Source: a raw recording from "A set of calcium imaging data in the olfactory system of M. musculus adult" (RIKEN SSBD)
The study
Two-photon GCaMP imaging in living adult mice of sensory neuron cell bodies, their axon terminals in olfactory bulb glomeruli, and mitral/tufted (M/T) cells, comparing activity during nasal airflow with activity during odors at several dilutions.

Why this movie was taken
It is one of many trials, not chosen for what it shows. A tracheotomized mouse gets valeraldehyde 1:100 (inferred from the file label) for 12 s, with artificial sniffing at one cycle per 0.6 s (inferred). GCaMP3 reports calcium in M/T cells, probably dendrites in glomeruli (inferred). Both panels show the same 211 x 32 µm strip, 0.66 µm per pixel. Top: fluorescence, lightly smoothed. Bottom: dF/F against the mean of 48-53 s, blurred by 4 µm: black no change, red +30%, yellow +80%, white +150% or more, blue -25%, cyan -50%. The 273 frames, 0.103 s apart, each average 3 scans and cover 48.0-75.9 s of an 81 s recording. Odor onset at about 55 s is inferred, so the end would be near 67 s; no stimulus or breathing trace exists. Motion and bleaching are uncorrected, and detector offset is not subtracted.

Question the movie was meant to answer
Does M/T cell calcium change around the odor period or with the sniff cycle, and if so where, when and in which direction?

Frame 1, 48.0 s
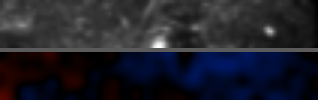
Mitral and tufted cells are the output neurons of the olfactory bulb. Each typically sends one apical dendrite into a single glomerulus, where its tuft receives glutamate from sensory axons that share one odorant receptor, while periglomerular and other interneurons inhibit it. Depolarization and spiking let calcium into these dendrites, and GCaMP3 reports that rise, smoothed over a few hundred milliseconds. Sensory neurons can also respond to airflow itself, so in this tracheotomized mouse each artificial sniff may drive the glomeruli even without odor. Valeraldehyde, expected at about 55 s, will test whether odor adds to, suppresses or leaves unchanged that background activity.

The tissue is now in its pre-odor state. Dim, mesh-like neuropil, probably intermingled dendritic tufts, fills most of the strip, with a thin dendrite-like process and a few compact bright profiles that could be cell bodies or thick dendrites; their resting brightness alone does not show that they are active. Calcium signal is a few percent above its own baseline mean at one end of the strip and about 5% below it, at most 10%, across much of the other half. That split may mean neighbouring glomerular territories fluctuate separately, perhaps at different sniff phases, but one frame cannot exclude noise or slight tissue movement.

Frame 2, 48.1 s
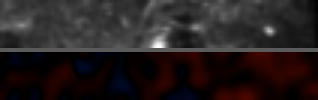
The M/T network is still in its pre-odor state, and its calcium signal hovers around the baseline mean. Across the half of the strip that was about 5% low, the neuropil has risen to about 3% above baseline, while the opposite half, which has lost the small excess at its end, stays within about 1% of its mean overall.

A sniff-driven volley from the sensory axons could depolarize many tufts together, and GCaMP3 can begin to rise within 0.1 s. The rise is shared by a whole territory, which independent noise would not produce, and the small isolated bright profile within it has moved by only about 0.2 µm, so calcium entry is at least as likely as tissue movement. The change at the opposite end is no larger than the scatter from sample to sample and needs no separate cause. Only a swing that returns about every 0.6 s in the same place would support sniff coupling. No individual dendrite or cell-like profile shows a distinct calcium transient.

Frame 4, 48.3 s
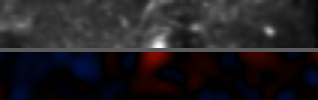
The M/T network stays in its unstimulated state, but one half of it has made a brief, shared rise. The neuropil around the small isolated bright profile averaged about 7% above baseline at 48.2 s, locally about 10%, and by 48.3 s it was back within about 1% of baseline. The other half stayed within 1% of its mean throughout, so noise cannot explain a territory-wide change, and the isolated profile kept its place to within about 0.3 µm, which gives no sign of tissue movement. GCaMP3 decays in roughly 0.2 s in other excitable cells [PMC4630588], so a small signal riding on ongoing calcium can begin to fall as soon as entry pauses. A sniff-driven volley into the tufts is therefore plausible, though a single rise cannot prove it.

The largest remaining excess, about 10-15%, lies over the thin dendrite-like process beside the large bright profile, which held its signal while the neuropil fell. A slightly later calcium entry there is possible; it would have to recur to count as dendritic activity.

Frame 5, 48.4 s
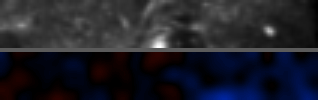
The M/T network is still at rest before odor, and one half of it is now in the low phase of a small swing. The territory with the small isolated bright profile, about 7% above baseline at 48.2 s, averages about 4% below it, with the deepest dip, about 15%, in dim neuropil. A steady fall over two samples fits calcium clearing from tufts once a brief input has ended, since GCaMP3 slows and flattens such a swing but does not abolish it. Inhibition by periglomerular and granule cells could deepen the low phase, but nothing here separates it from the end of excitation. Less than one full 0.6 s cycle has been seen, so sniff coupling remains to be shown.

The thin dendrite-like process has followed the neuropil down, from about 8% above baseline to about 2%, roughly 0.1 s later than its surroundings. The bright cell-like profiles show no clear transient, and the neuropil in the other half stays at its mean, so the swing belongs to one territory rather than to the whole field.

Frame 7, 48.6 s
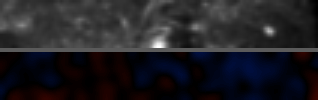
The M/T network remains in its pre-odor state, but the half of the strip with the small isolated bright profile has now gone through one full swing. Its neuropil, about 5% low at 48.0 s and 7% high at 48.2 s, sank to about 5% below baseline at 48.5 s, locally 10%, and is now climbing back. Two lows about half a second apart fit a sniff-driven rhythm in the tufts, and a dip shared by a whole territory over several samples is not independent noise. Nor does movement explain it easily: the isolated profile stays within about 0.3 µm and keeps its width, and the other half does not swing at all. The amplitude is small because GCaMP3 smooths a 0.6 s cycle. Sniff drive would predict another rise near 48.8 s.

The thin dendrite-like process lost its excess and fell to about 6% below baseline with the neuropil, so it takes part in the same cycle rather than holding a sustained calcium load. The bright cell-like profiles hold steady.

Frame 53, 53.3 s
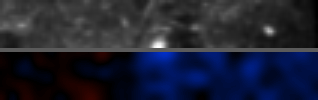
The M/T network is still in its pre-odor state, and the half holding the small isolated bright profile now shows a steady rhythm. Its neuropil averaged 8% low at 52.7 s, returned to about baseline by 52.9-53.0 s, and has sunk again to about 7% low at 53.3 s. This is one cycle of a swing of about 5-6% either side of the mean that has recurred every 0.60 s since 48 s, the inferred sniff period. The other half has no comparable rhythm, staying within about 1% of its mean most of the time, with a brief excess of about 4% at 52.7-52.8 s.

Nasal airflow is the probable driver. In other mice, sensory neurons and M/T cells follow the sniff rhythm without odor, at least partly because sensory neurons are mechanosensitive [PMC7378796]. The oblique, dendrite-like process beside the large bright profile cycles by about 7%, a few hundredths of a second later than the neuropil, and looks thinner when it and its surroundings are dim. Tissue movement is an unlikely cause, because the isolated profile shows no displacement at this rhythm beyond about 0.1 µm. One territory therefore seems to be driven by air alone, while its neighbour is not.

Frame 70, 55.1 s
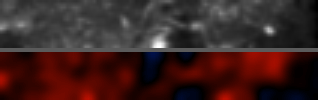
The M/T network may be leaving its pre-odor state, because the two halves have risen together for the first time in the samples seen. The half with the small isolated bright profile made another swing, from about 8-9% low at 54.5-54.6 s to 7% high at 54.8-54.9 s and back to baseline at 55.0 s. By the 0.6 s rhythm it should now be low again. Instead, at 55.1 s its neuropil and that of the other half, which hardly follows the sniff rhythm, both average about 10% above baseline, locally 15-20%.

Odor-driven sensory axons could be starting to depolarize tufts across several glomeruli. The interval since odor onset cannot be judged, because the onset time was itself inferred from calcium signals. The oblique dendrite-like process has not joined in and sits slightly low, as its sniff phase would predict. The isolated profile jittered by less than 1 µm just before this sample, which could not lift two whole territories together. Calcium entry should persist or grow over the next few samples, while a brief shift should reverse.

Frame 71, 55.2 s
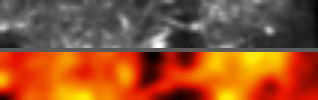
The M/T network has switched into a strong, shared excitation, most likely the first odor response. Within about 0.1 s, neuropil in both halves climbed from about 10% to roughly 40-75% above baseline, far beyond the earlier swings of less than 10%. Valeraldehyde carried by one sniff probably fired many sensory axons nearly together, and their glutamate depolarized the tufts and let calcium in.

The rise follows the dendritic mesh, while the dark gaps between the two territories stay near baseline. Stray light would lift dim tissue at least as much in relative terms, and the main structures keep their places, so a focus shift alone is unlikely. The two halves may be separate glomeruli recruited together. The small isolated bright profile appears to gain about 20%, but it stands out no more above its surroundings than before, so that gain is the brighter neuropil around and over it. It shows no detectable response of its own.

The 55.1 s rise was probably the start of this response.

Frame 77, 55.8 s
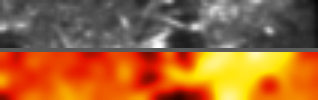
The M/T network has completed its first odor-driven calcium wave and is starting a second, with the two territories now behaving differently. The half with the small isolated bright profile climbed to about 100-150% above baseline by 55.4 s, eased to roughly 60-90% at 55.7 s, and is rising again. The other half peaked earlier and lower, near 60-70% at 55.3 s, sank to about 20-30%, and is also recovering. Rises about 0.6 s apart match the inferred sniff period, so each odor-laden sniff probably delivers a fresh glutamate volley before calcium has cleared. Weaker sensory input or stronger interneuron inhibition could explain the lower half.

The curved dendrite-like process reached about 80-90% at 55.4-55.5 s while keeping its shape, which supports real calcium entry, perhaps in a dendrite serving the stronger territory. The gaps, which I said stayed near baseline, partly brightened too, probably from out-of-focus neuropil.

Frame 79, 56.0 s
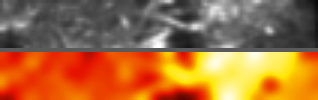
The M/T network is at the top of its second odor-driven wave, and the two territories again keep different time. The weaker half peaked at about 50-65% above baseline at 55.9 s and has already slipped to roughly 40-45%. Most neuropil in the half with the small isolated bright profile went from about 80-105% to 90-140% and is still at its height. The weaker half also crested about 0.1 s earlier in the first wave, and its two peaks lie about 0.6 s apart, so each sniff probably re-excites both sets of tufts. Longer or stronger sensory input could prolong calcium entry in one, while interneuron inhibition or weaker drive may end it sooner in the other.

The curved dendrite-like process climbed to about 90-95% with little change in shape. It again follows the stronger territory, supporting a link to it. The dim tissue beside it also kept rising as the weaker half fell, perhaps through fine dendrites or out-of-focus signal. The isolated bright profile still stands out no more above its surroundings than before odor, so its apparent gain comes from the neuropil around and over it.

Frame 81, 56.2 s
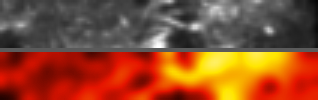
The M/T network is between sniff-driven volleys, and calcium is now leaving the tufts faster than it enters throughout the strip. From 56.0 to 56.2 s the stronger territory fell steadily from about 90-140% to 50-95% above baseline, and the weaker half from about 40-45% to 15-30%. Both declined together with the main structures in place, so sensory glutamate release has probably ebbed while pumps and exchangers remove calcium. Interneuron inhibition may help end the firing, but it cannot be separated from clearance here.

The weaker half lost roughly half its signal in 0.2 s, as did dim tissue beyond the isolated bright profile, while the brightest neuropil and the curved dendrite-like process (still near 70-75%) lost less. Input probably outlasts the main volley there, or more calcium has to be cleared. Falls this quick show that GCaMP3 in these dendrites can follow a 0.6 s cycle, as the smaller pre-odor rhythm also required. The next rise is due around 56.3-56.4 s.

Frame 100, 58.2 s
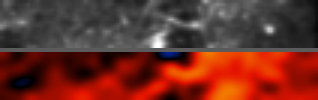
The M/T network is still being driven by odor about once per sniff, and its crests are lower mainly because less calcium is left between volleys. In the stronger territory, calcium rose from about 35% above baseline at 57.5 s to roughly 70-80% at 57.7 s, then drained to about 30-40% around 58.1-58.2 s. That rise of about 35% of baseline matches the one in the second wave, which started from a floor above 60%. Each volley therefore delivers about as much calcium entry as before, while a sustained component has faded, through sensory adaptation, growing interneuron inhibition or fuller clearance.

The weaker half has changed more: its crest fell from about 60% to 25%, and its rise per sniff from about 20% to 13%. It still leads, but by only about 0.04 s, so both halves now crest in the same sample near 57.7 s. The curved dendrite-like process stays elevated between volleys, at about 40%, suggesting lingering input or incomplete clearance.

Small patches below baseline, beside the bright structure at the weaker half's far end and above the dark gap, probably reflect slight tissue displacement, because nearby structures also changed appearance; they are not good evidence of inhibition.

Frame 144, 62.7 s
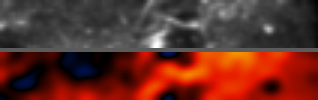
After more than seven seconds of odor, the M/T network still responds once per sniff, and adaptation has continued in both territories. The stronger territory's calcium drained to about 15-20% above baseline at 62.3-62.4 s, jumped within 0.2 s to a crest of roughly 40-50% at 62.6 s, and is already easing. That crest is well below the 70-80% of 57.7 s. The rise per sniff shrank less, from about 35% to 27% of baseline, so the fading of sustained calcium accounts for more of the loss than the fading of each volley. The curved dendrite-like process fell to about 25-30% at the trough and reached about 50% at the crest, so it keeps more signal than the neuropil, consistent with lingering input or slower clearance.

The weaker half now swings only from about 3% to 10%. A patch of its neuropil dipped about 5-10% below baseline at the trough and returned near it at the crest. Inhibition of tonically active tufts is possible there, but the tissue has shifted by about 1 µm since before odor, which could also lower it. The isolated bright profile remains without a response of its own.

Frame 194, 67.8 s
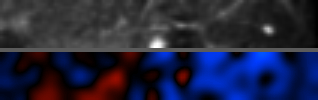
The M/T network has lost its odor-driven excitation, and the territory that responded most strongly has fallen below its pre-odor level. After a last crest near 66.8 s its neuropil reached baseline by 67.2 s, then sank without the crest due near 67.4 s to about 15% below by 67.8 s, locally 25%. Odor delivery probably ended near 67 s, so the odor-laden sensory volleys have stopped. The undershoot suggests that the airflow-driven activity included in the baseline has been silenced too, by adapted sensory axons, lasting interneuron inhibition or spike-triggered afterhyperpolarization. Elsewhere, suppression of M/T calcium was nearly always matched by reduced glutamate input [PMC8059884], which favours the first.

Bleaching alone would not produce such a fast, local fall, and the isolated bright profile stays near baseline, keeps its width and has moved only about 1 µm. Not every dendrite sinks: the thin process bridging the dark gap stays well above its pre-odor brightness and is rising again after a dip near 67.3 s, and an oblique process now stands out in the dimmed neuropil.

The weaker half remains mixed, with patches 10-20% above baseline beside lower ones. Its most persistent low patch outlasts the odor response, which favours displacement over odor-driven inhibition there.

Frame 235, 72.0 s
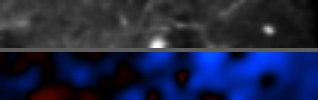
The M/T network has settled into a lasting depression rather than recovering. In the territory that responded most strongly, neuropil still averages about 15% below its pre-odor level, locally up to 25%, some 5 s after inferred odor offset. Its 0.6 s rhythm, about 5-6% either side of the mean before odor, has shrunk to about 1%. GCaMP3 fell substantially within 0.2 s between volleys, so slow clearance cannot explain this; calcium entry itself is probably reduced. Artificial sniffing has not stopped, because the oblique dendrite-like process beside the large bright profile still cycles every 0.6 s by about 5%. Airflow therefore continues while one territory no longer follows it, which points to adapted sensory input or prolonged inhibition.

One dendrite did the opposite. The thin process bridging the dark gap rose after odor ended, held about twice its pre-odor brightness from about 68.3 to 69.5 s, and then lost most of that excess by about 71 s. This resembles the OFF responses of some juxtaglomerular neurons [PMC3578271], although a small depth shift could contribute.

The isolated bright profile stays near baseline, which argues against uniform bleaching. The weaker half averages only about 2% low, so the deeper depression falls where odor drive was stronger.

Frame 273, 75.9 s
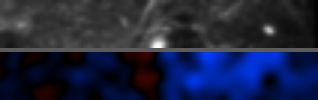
The M/T network remains depressed at the end of the movie, some 9 s after inferred odor offset, but its sniff rhythm is beginning to return. In the territory that was driven hardest, neuropil still averages about 11-16% below its pre-odor level, locally about 20-25%, while the isolated bright profile stays near baseline. Over the last 0.6 s this territory went from a low at 75.4-75.5 s to a crest at 75.7-75.8 s and is falling again. Since about 72.6 s such cycles have reached about 3% either side of the mean, roughly half the pre-odor swing and about twice that of the seconds before. Airflow-driven calcium entry is therefore recovering from adaptation or inhibition before the mean level has.

The oblique, probably dendritic process beside the large bright profile rose from about 11% below baseline at 75.5 s to about 6% above it at 75.8 s and is easing. Similar crests have come about every 0.6 s since 72 s, so this is sniff-locked activity rather than a move of the focal plane; the isolated profile shows no such motion. The thin process over the dark gap has faded back to its pre-odor brightness. The weaker half lies near baseline.

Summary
Odor-sensitive sensory axons release glutamate in olfactory bulb glomeruli, depolarizing M/T dendrites, while interneurons restrain them; GCaMP3 reports the resulting calcium. From 48 to 55 s the half of the strip holding the small isolated bright profile rose and fell by about 6% every 0.60 s, the inferred sniff period, while the other half varied by about 1%. At 55.1-55.2 s both rose abruptly, probably as odor-laden sniffs fired many axons together. The stronger, sniff-coupled territory averaged about 100% above baseline at its peak, locally up to 145%, and the weaker one about 60%.

Calcium then crested every 0.6 s until 66.8 s, as volleys alternated with clearance. Average crests in the stronger territory fell to about 70% by 57.7 s and 40% by 62.6 s, mostly because the sustained level between volleys faded; the rise per sniff shrank less, from about 36% to 27%. The weaker half ended with crests of 5-10%. Along the kymograph line beside the large bright profile crests hardly shrank, so adaptation was uneven. After 67 s the stronger territory sank about 15% below baseline and lost most of its rhythm, which regrew to about 3% by 73-76 s, while the weaker half returned near baseline.

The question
The movie largely answers it. M/T calcium clearly increases during the odor period in both territories, more where the isolated bright profile lies, from 55.1-55.2 s to about 67 s, with 20 crests in 12 s.

Sniff coupling is also present before odor, but only in the stronger territory and the oblique process beside the large bright profile (48.6, 53.3 s). Landmarks show no matching movement. After odor, calcium decreases in the stronger territory while the oblique process keeps its 0.6 s cycle, so sniffing had not stopped (72.0, 75.9 s). Three further trials in the same field show the same onset, coupling and depression. No breathing trace, odor-free trial or calcium-insensitive label is available, so airflow as the driver and the cause of the depression are inferred.

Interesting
1. The most excited territory fell below baseline for at least 8 s and stopped following a sniff that another dendrite still followed. Adapted sensory input is a good candidate: in other mice, habituation of glomerular responses was mainly peripheral and lasted minutes [PMC4585128]. Inhibition remains possible. I am confident of the drop, less of its cause. Imaging axon terminals in the same protocol, with and without GABA-receptor block, would separate them.

2. The two territories differ in airflow coupling and adaptation: one follows air alone and keeps strong sniff-locked crests with odor, the other responds mainly to odor and fades. They may be glomeruli with different mechanical sensitivity, receptor affinity or inhibition. I am fairly sure of the divergence, but not that they are separate glomeruli. Odor-free airflow at several speeds would test it.

3. A thin process bridging the dark gap brightened after odor ended, to about twice its pre-odor level at 68-69.5 s, and faded by about 73 s, while surrounding neuropil was depressed. It did so in all four trials, so it may be an OFF response. A small depth shift is not excluded; odors of different duration and a reference label would test it. By contrast, the isolated bright profile had no detectable odor response of its own, its apparent gain coming from surrounding neuropil.

